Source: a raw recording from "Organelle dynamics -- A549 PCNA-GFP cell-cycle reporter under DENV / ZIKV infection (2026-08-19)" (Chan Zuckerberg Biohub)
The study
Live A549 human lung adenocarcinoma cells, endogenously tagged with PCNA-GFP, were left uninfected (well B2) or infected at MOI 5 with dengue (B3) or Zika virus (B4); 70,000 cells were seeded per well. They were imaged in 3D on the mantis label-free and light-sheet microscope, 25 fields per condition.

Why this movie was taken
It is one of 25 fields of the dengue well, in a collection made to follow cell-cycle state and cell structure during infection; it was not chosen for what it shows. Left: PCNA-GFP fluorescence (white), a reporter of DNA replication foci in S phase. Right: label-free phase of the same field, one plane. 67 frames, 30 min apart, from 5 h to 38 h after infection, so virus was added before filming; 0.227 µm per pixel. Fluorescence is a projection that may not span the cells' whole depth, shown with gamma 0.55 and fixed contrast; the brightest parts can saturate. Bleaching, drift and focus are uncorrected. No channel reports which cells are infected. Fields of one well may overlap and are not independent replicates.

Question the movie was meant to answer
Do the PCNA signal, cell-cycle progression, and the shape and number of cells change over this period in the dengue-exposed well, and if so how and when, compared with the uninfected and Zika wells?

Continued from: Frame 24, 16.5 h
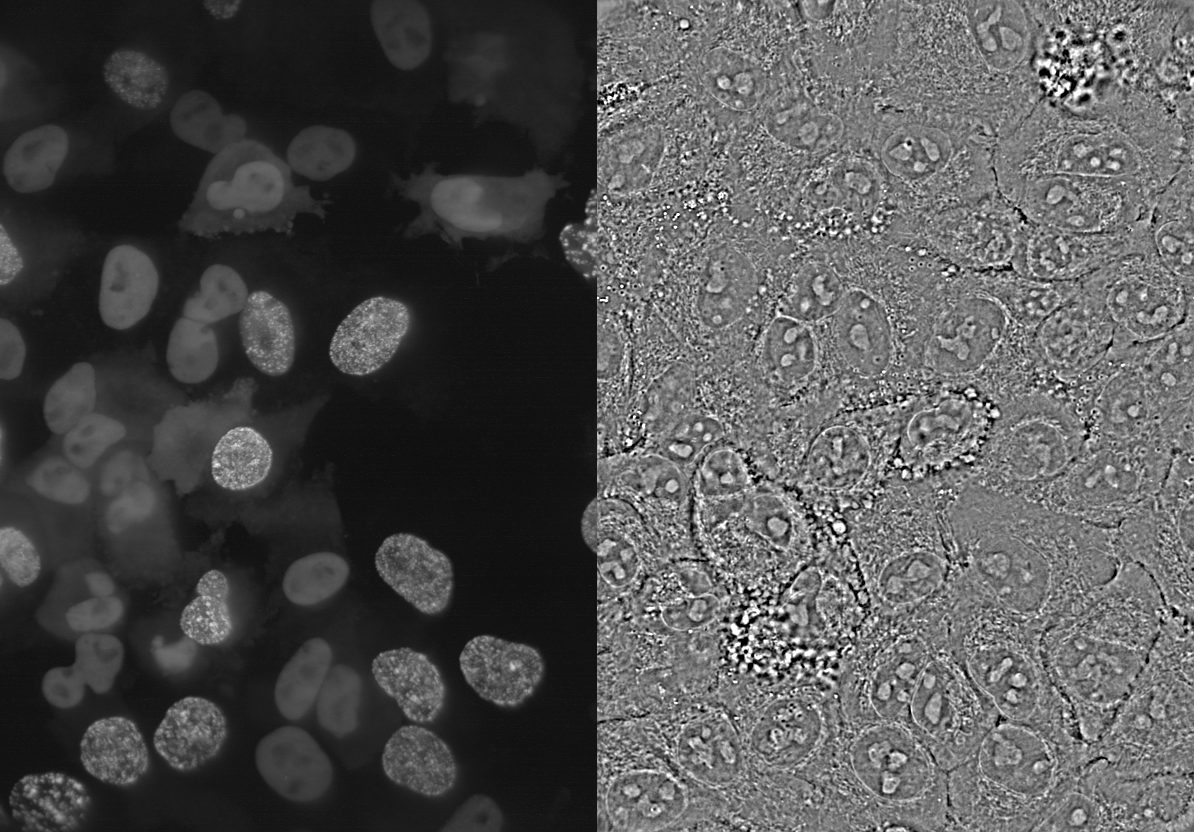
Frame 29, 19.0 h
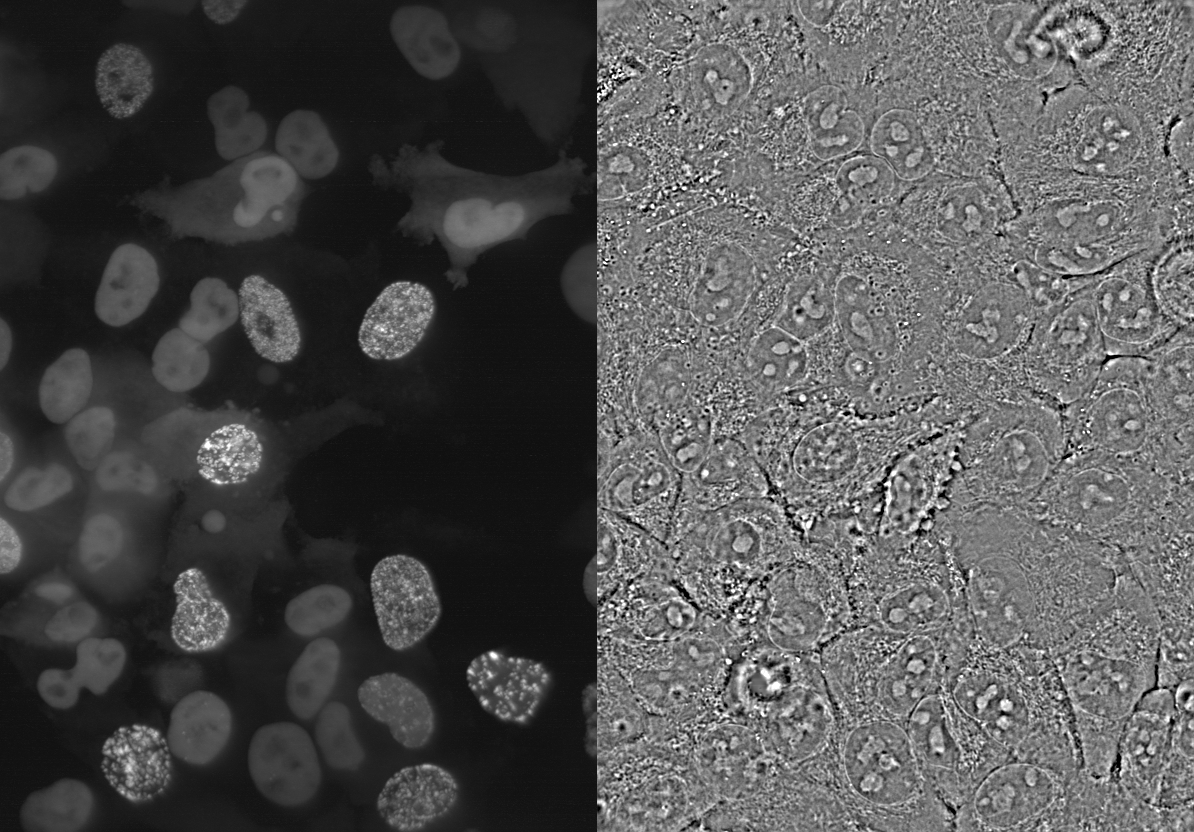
Replication is finishing in several of these cells faster than others are starting it, with no clear new S-phase entry. The bottom-left corner nucleus and one cut by the right edge lose their PCNA foci by 17.0 h. A lower-right nucleus loses most of its foci between 17.0 and 17.5 h but keeps a fine speckle to 19.0 h, so its S phase may be unfinished. One of the lower-left pair coarsens, then turns diffuse between 18.5 and 19.0 h, while its partner and the far lower-right nucleus reach large, sparse foci, suggesting late S. The right-edge cell rounds up with dimmer, spread-out PCNA by 19.0 h, probably entering mitosis after a G2 of about 2 h.

The two dying cells' blebs condense into compact bodies by 18.0–18.5 h, as the lower cell's PCNA remnant disperses and fades, consistent with late apoptosis.

In the late-separating upper pair, both nuclei are misshapen and one has a small PCNA-positive body beside it, possibly a micronucleus from faulty segregation. No comparable death follows elsewhere, and infection remains unmarked.

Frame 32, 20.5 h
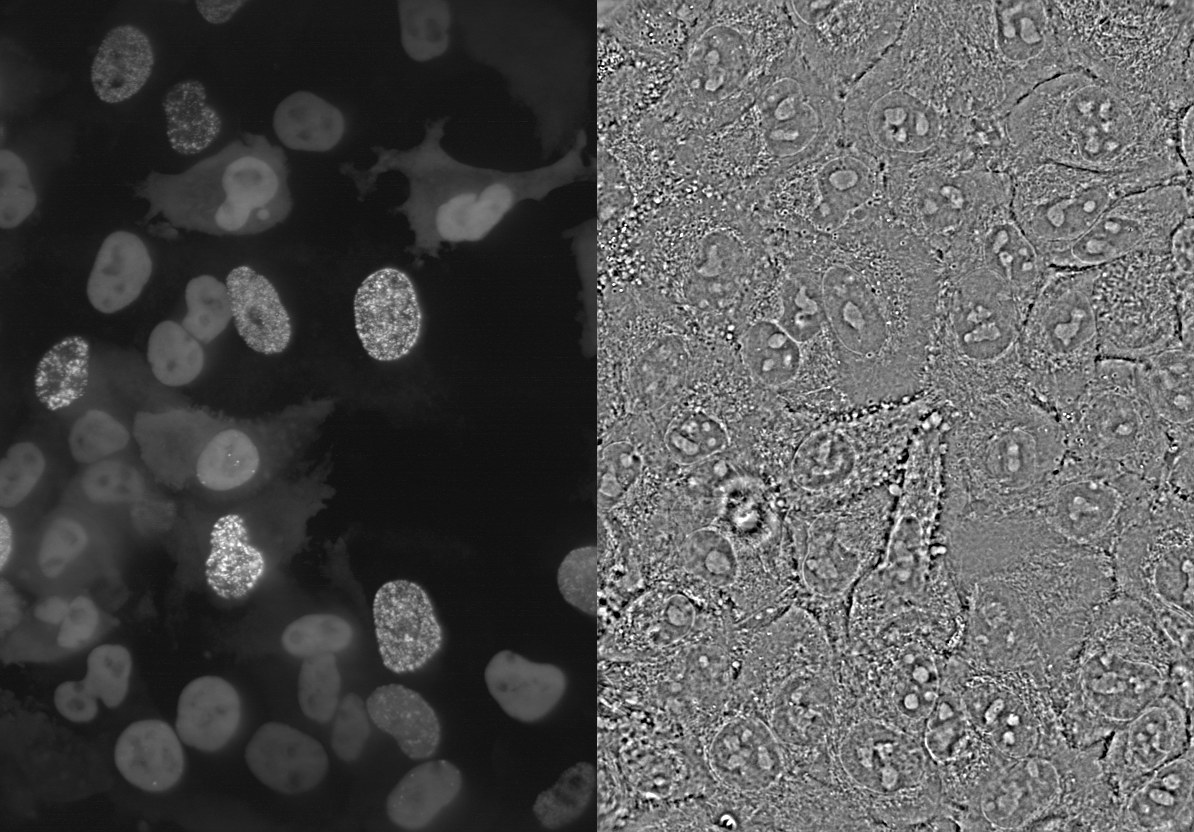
Four cells finish S phase in this interval while two begin it, so replication is being completed rather than stalling. The far lower-right nucleus loses its large, sparse foci by 19.5 h. The central, lower-left and bottom-right nuclei each coarsen to a few large spots, then turn almost smooth between 20.0 and 20.5 h. That abrupt end fits clamp unloading as the last late-replicating domains finish, so these cells are probably entering G2. All four began S in view, at 6.5–9 h, so their S phases lasted about 11.5–14 h, long beside the roughly 7 h measured with a PCNA reporter in HeLa cells (PMC3447815). A left-hand nucleus and the lobed one at upper left go from diffuse to punctate within 30 min, as expected of G1 cells firing origins. The pinched nucleus remains in S.

The bottom-left corner cell rounds up with diluted PCNA by 19.5 h, suggesting mitosis after a G2 of about 2.5 h; its daughters are not clear.

The lower dead cell, still carrying a PCNA haze, apparently moves across the sheet by 20.5 h, and the upper one is gone, so the remains have probably detached. The late-separating pair stays misshapen, with PCNA still partly cytoplasmic about 15 h after division.

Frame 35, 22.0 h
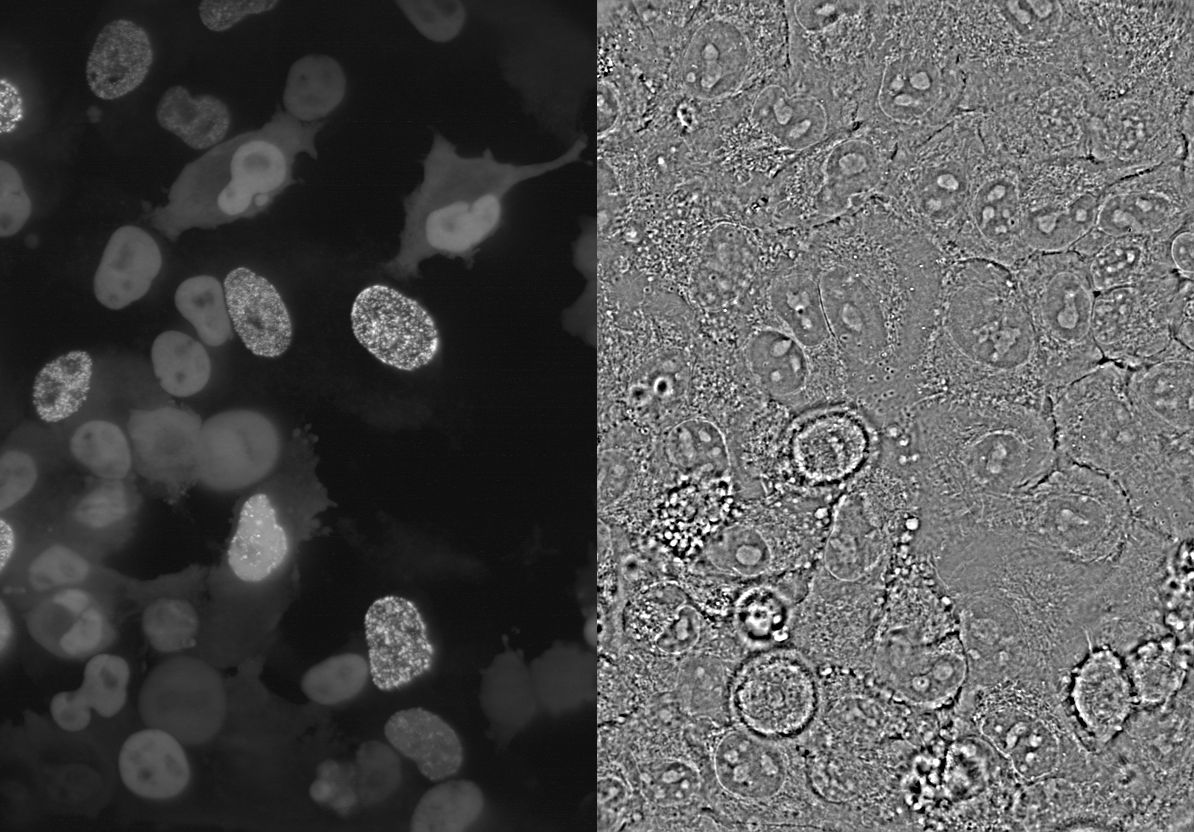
Many of these cells move from G2 into mitosis together, while apoptosis returns among them. The far lower-right nucleus, which lost its last foci by 19.5 h, gives way to PCNA diluted through a round cell at 21.5 h and to two blebbing daughters at 22.0 h. The central nucleus follows: its PCNA becomes patchy at 21.5 h, probably as chromatin condenses, then fills a rounded cell. Both support the G2 reading, with a G2 of only about 1.5–2 h. A lower-left cell rounds up about 3 h after losing its foci. The bottom-centre cell, free of foci since 15.0 h, rounds at 21.0 h and divides, so G2 can last 6 h in this sheet and still end in mitosis. Two cells without visible PCNA show separating chromosome plates at the right and upper right.

The pinched nucleus relaxes and its dense foci thin to a few spots in bright diffuse PCNA. Either S phase is ending or there is a pause before the last domains replicate; one drop in foci cannot decide.

Between the lower nuclei, a small nucleus breaks into PCNA-positive bodies by 21.0 h amid blebs, consistent with apoptosis; a second blebbing mass at left suggests another death. Without an infection marker, neither can be attributed to dengue.

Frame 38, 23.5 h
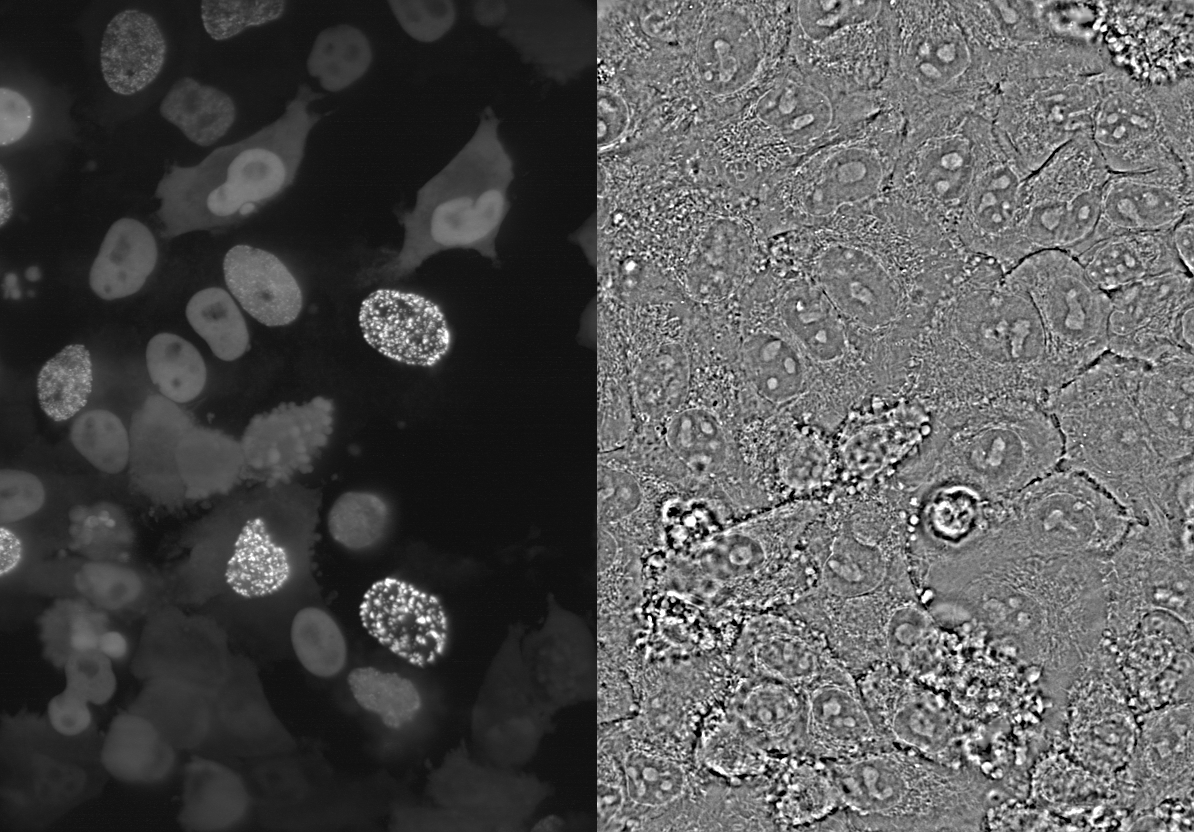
Cells queued in G2 pass through mitosis while apoptosis spreads. The central rounded cell has split by 22.5 h, although one daughter still blebs vigorously an hour later. The bottom-right cell rounds at 22.5 h and a lower-left nucleus gives way to cell-wide PCNA by 23.0 h, supporting a G2 of roughly 2–2.5 h.

The pinched nucleus refills with coarse foci between 22.5 and 23.5 h, so its S phase was not over. A lull is the simplest reading: in HeLa cells PCNA foci also drop sharply in size and then rise again as replication shifts from mid-S sites to the nuclear periphery (PMC3447815). Clamp reloading under stress is also possible. The oval nucleus's fading foci may therefore not mean completion either. Two right-hand nuclei coarsen, fitting later S, while the upper left-edge one turns diffuse by 23.5 h, probably entering G2.

At left, the suspected dying cell breaks into PCNA-positive bodies by 23.0 h, and a cell below collapses into blebs by 23.5 h. A lower-right nucleus, still speckled since its foci thinned at 17.5 h, crumples within a blebbing mass, probably dying without dividing. Dengue could contribute, but infection is unmarked.

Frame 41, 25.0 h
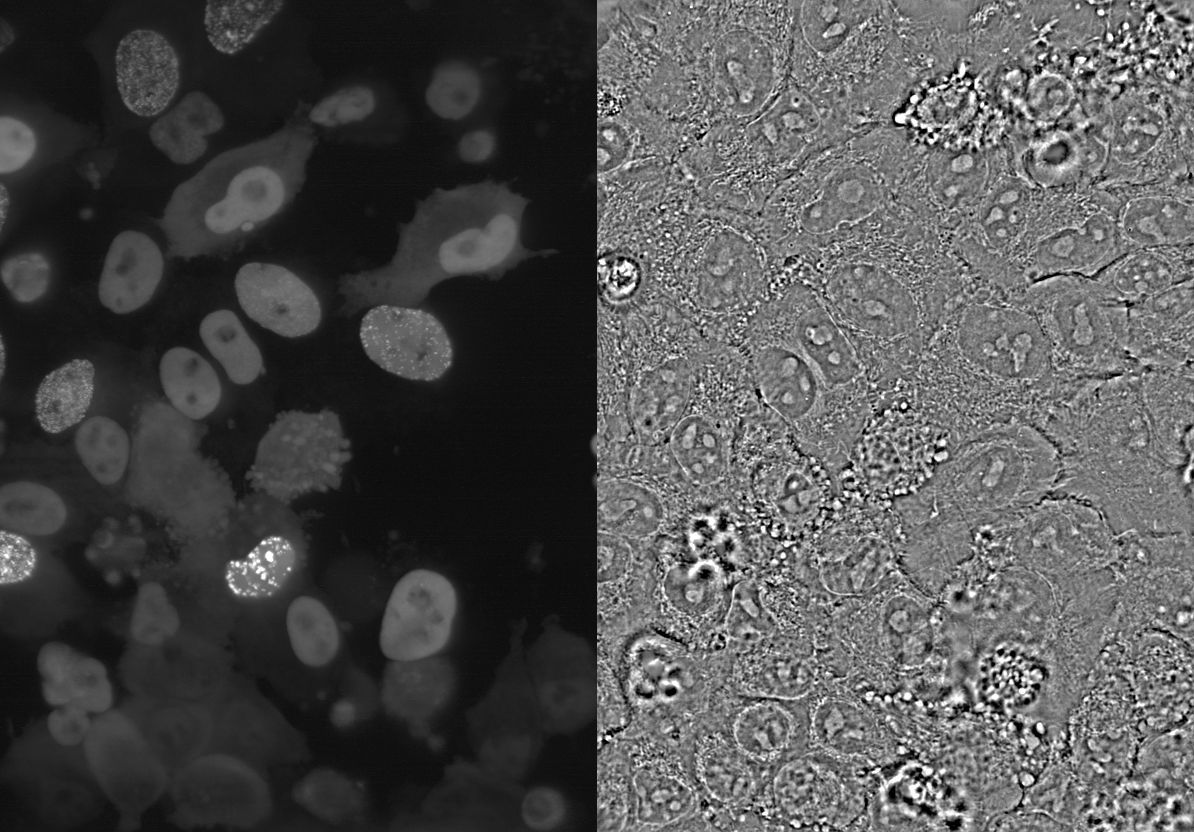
Several cells complete replication while others die, and no new S-phase entry or division is clear. The lower-right nucleus, whose abrupt start was seen at 11.0 h, passes from dense, coarse PCNA foci to a few large spots at 24.0 h and diffuse PCNA by 24.5 h, ending an S phase of about 13.5 h. The isolated nucleus above it, at the right, has been replicating since about 7.5 h; it coarsens steadily to 24.0 h, then thins to sparse, small foci, about 17 h after it began. The oval one becomes nearly smooth, though a lull cannot yet be excluded in either. The pinched nucleus, now kidney-shaped, consolidates its signal into large clusters, supporting late S after its lull.

One daughter of the central mitosis still blebs about 2.5 h after division with cell-wide PCNA, so its cortex has been slow to settle; stress is possible.

The crumpled lower-right nucleus shrinks to a small remnant, supporting death. At upper right, a smooth nucleus crumples by 25.0 h as its cell blebs, probably another apoptosis. A refractile body beside the left edge drifts between frames, as a detached dead cell would. The late-separating pair still has cytoplasmic PCNA and no foci, about 19 h after division. Infection remains unmarked.

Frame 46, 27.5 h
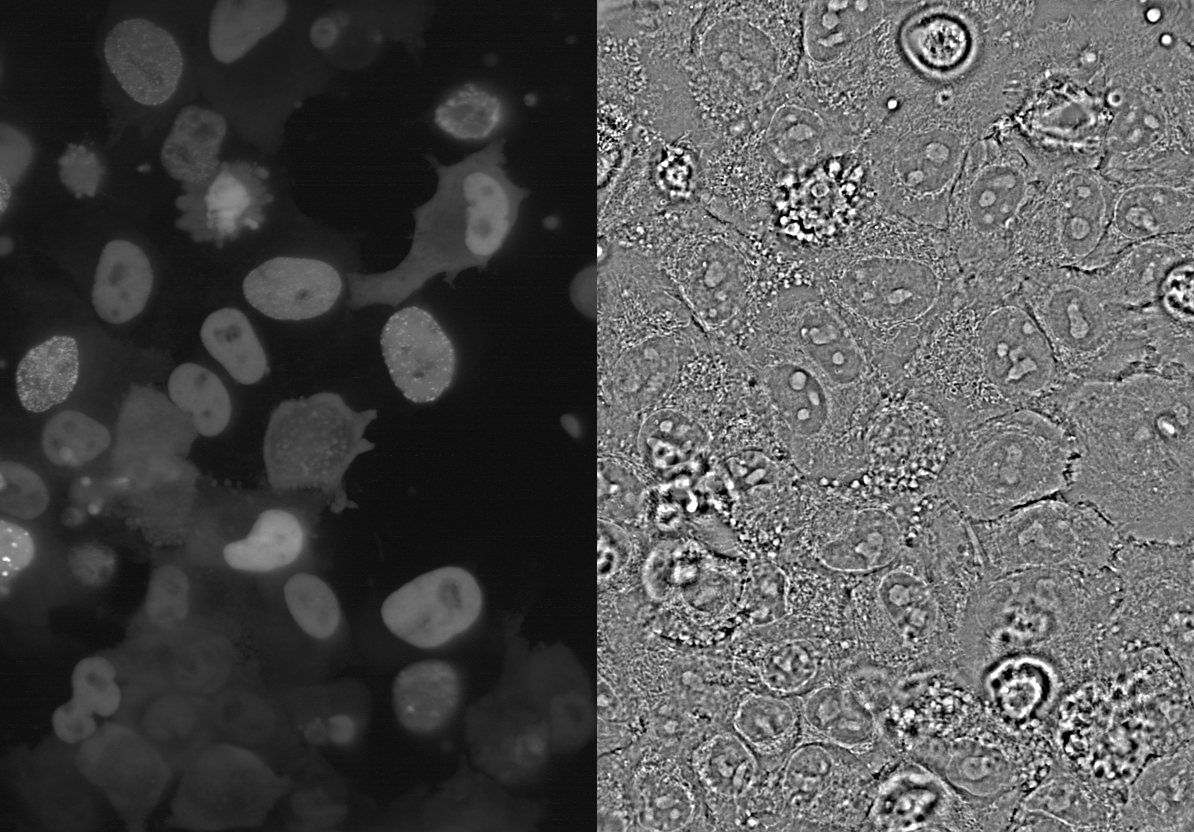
Death gains ground in the sheet while replicating cells finish S phase, and one edge cell probably enters mitosis. The kidney-shaped nucleus loses its large PCNA clusters between 25.0 and 25.5 h and stays smooth for two more hours, so this time its late-replicating DNA is probably finished and it is in G2. The topmost nucleus loses its foci by 26.5 h. Its upper-left neighbour also smooths by 26.0 h but is faintly speckled again at 27.5 h, so a lull is possible there. At the upper left edge, a bright nucleus free of foci since 23.5 h spreads its PCNA through a sharply bordered cell at 26.5 h that is rounded by 27.0 h, giving a G2 of about 3 h.

The left cell of the late-separating pair collapses into blebs between 27.0 and 27.5 h, its PCNA no longer confined to the nucleus. It had a misshapen nucleus and no recorded S-phase foci, so death after faulty division is plausible. At upper right, the dying cell detaches and a neighbouring nucleus crumples by 26.0 h; a lower-right cell becomes a blebbing mass.

The slow central daughter stops blebbing and spreads protrusions, arguing for delayed recovery, though its PCNA remains cell-wide. Dengue's role remains unresolved.

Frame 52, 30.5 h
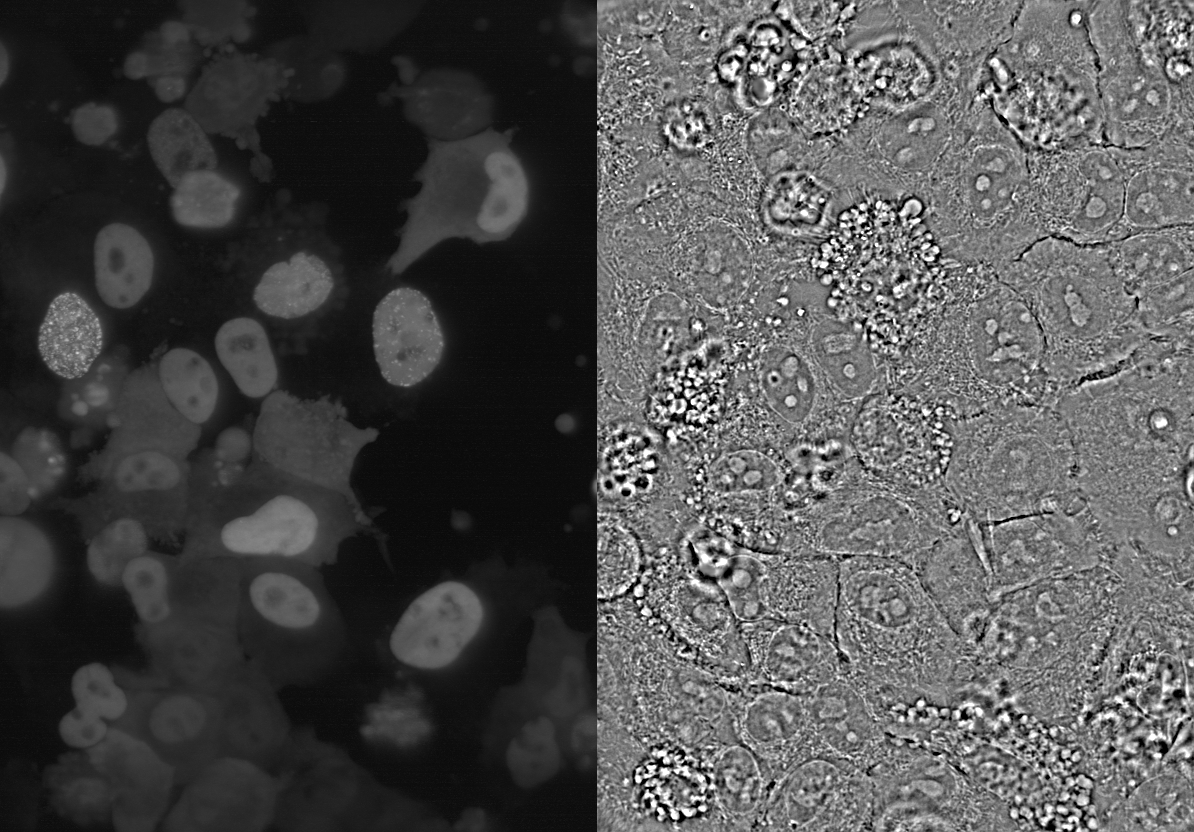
Death now takes cells that were intact moments earlier, while others still go from G2 into mitosis. The central oval nucleus keeps a smooth outline and fine PCNA texture through 30.0 h, then crumples by 30.5 h as its whole cell erupts in blebs. A left-hand diffuse nucleus shrinks at 30.0 h and breaks into PCNA-bright bodies by 30.5 h, consistent with apoptosis. The upper-left speckled nucleus collapses by 28.0 h, leaving its possible lull unresolved.

The left-edge nucleus loses its large foci by 28.0 h, and its PCNA is diluted through a rounded cell at 30.5 h, implying a G2 of about 2–2.5 h. The topmost cell rounds at 29.5 h and probably divides, about 3 h after losing its foci. The kidney-shaped nucleus has stayed diffuse for 5 h and the large lower-right one for 6 h, so G2 is long in both, though the bottom-centre cell divided after a similar wait. The left-hand nucleus stays densely punctate, and the isolated right-hand one keeps sparse foci.

Deaths are accumulating, but without an infection marker, dengue cannot be separated from other stress.

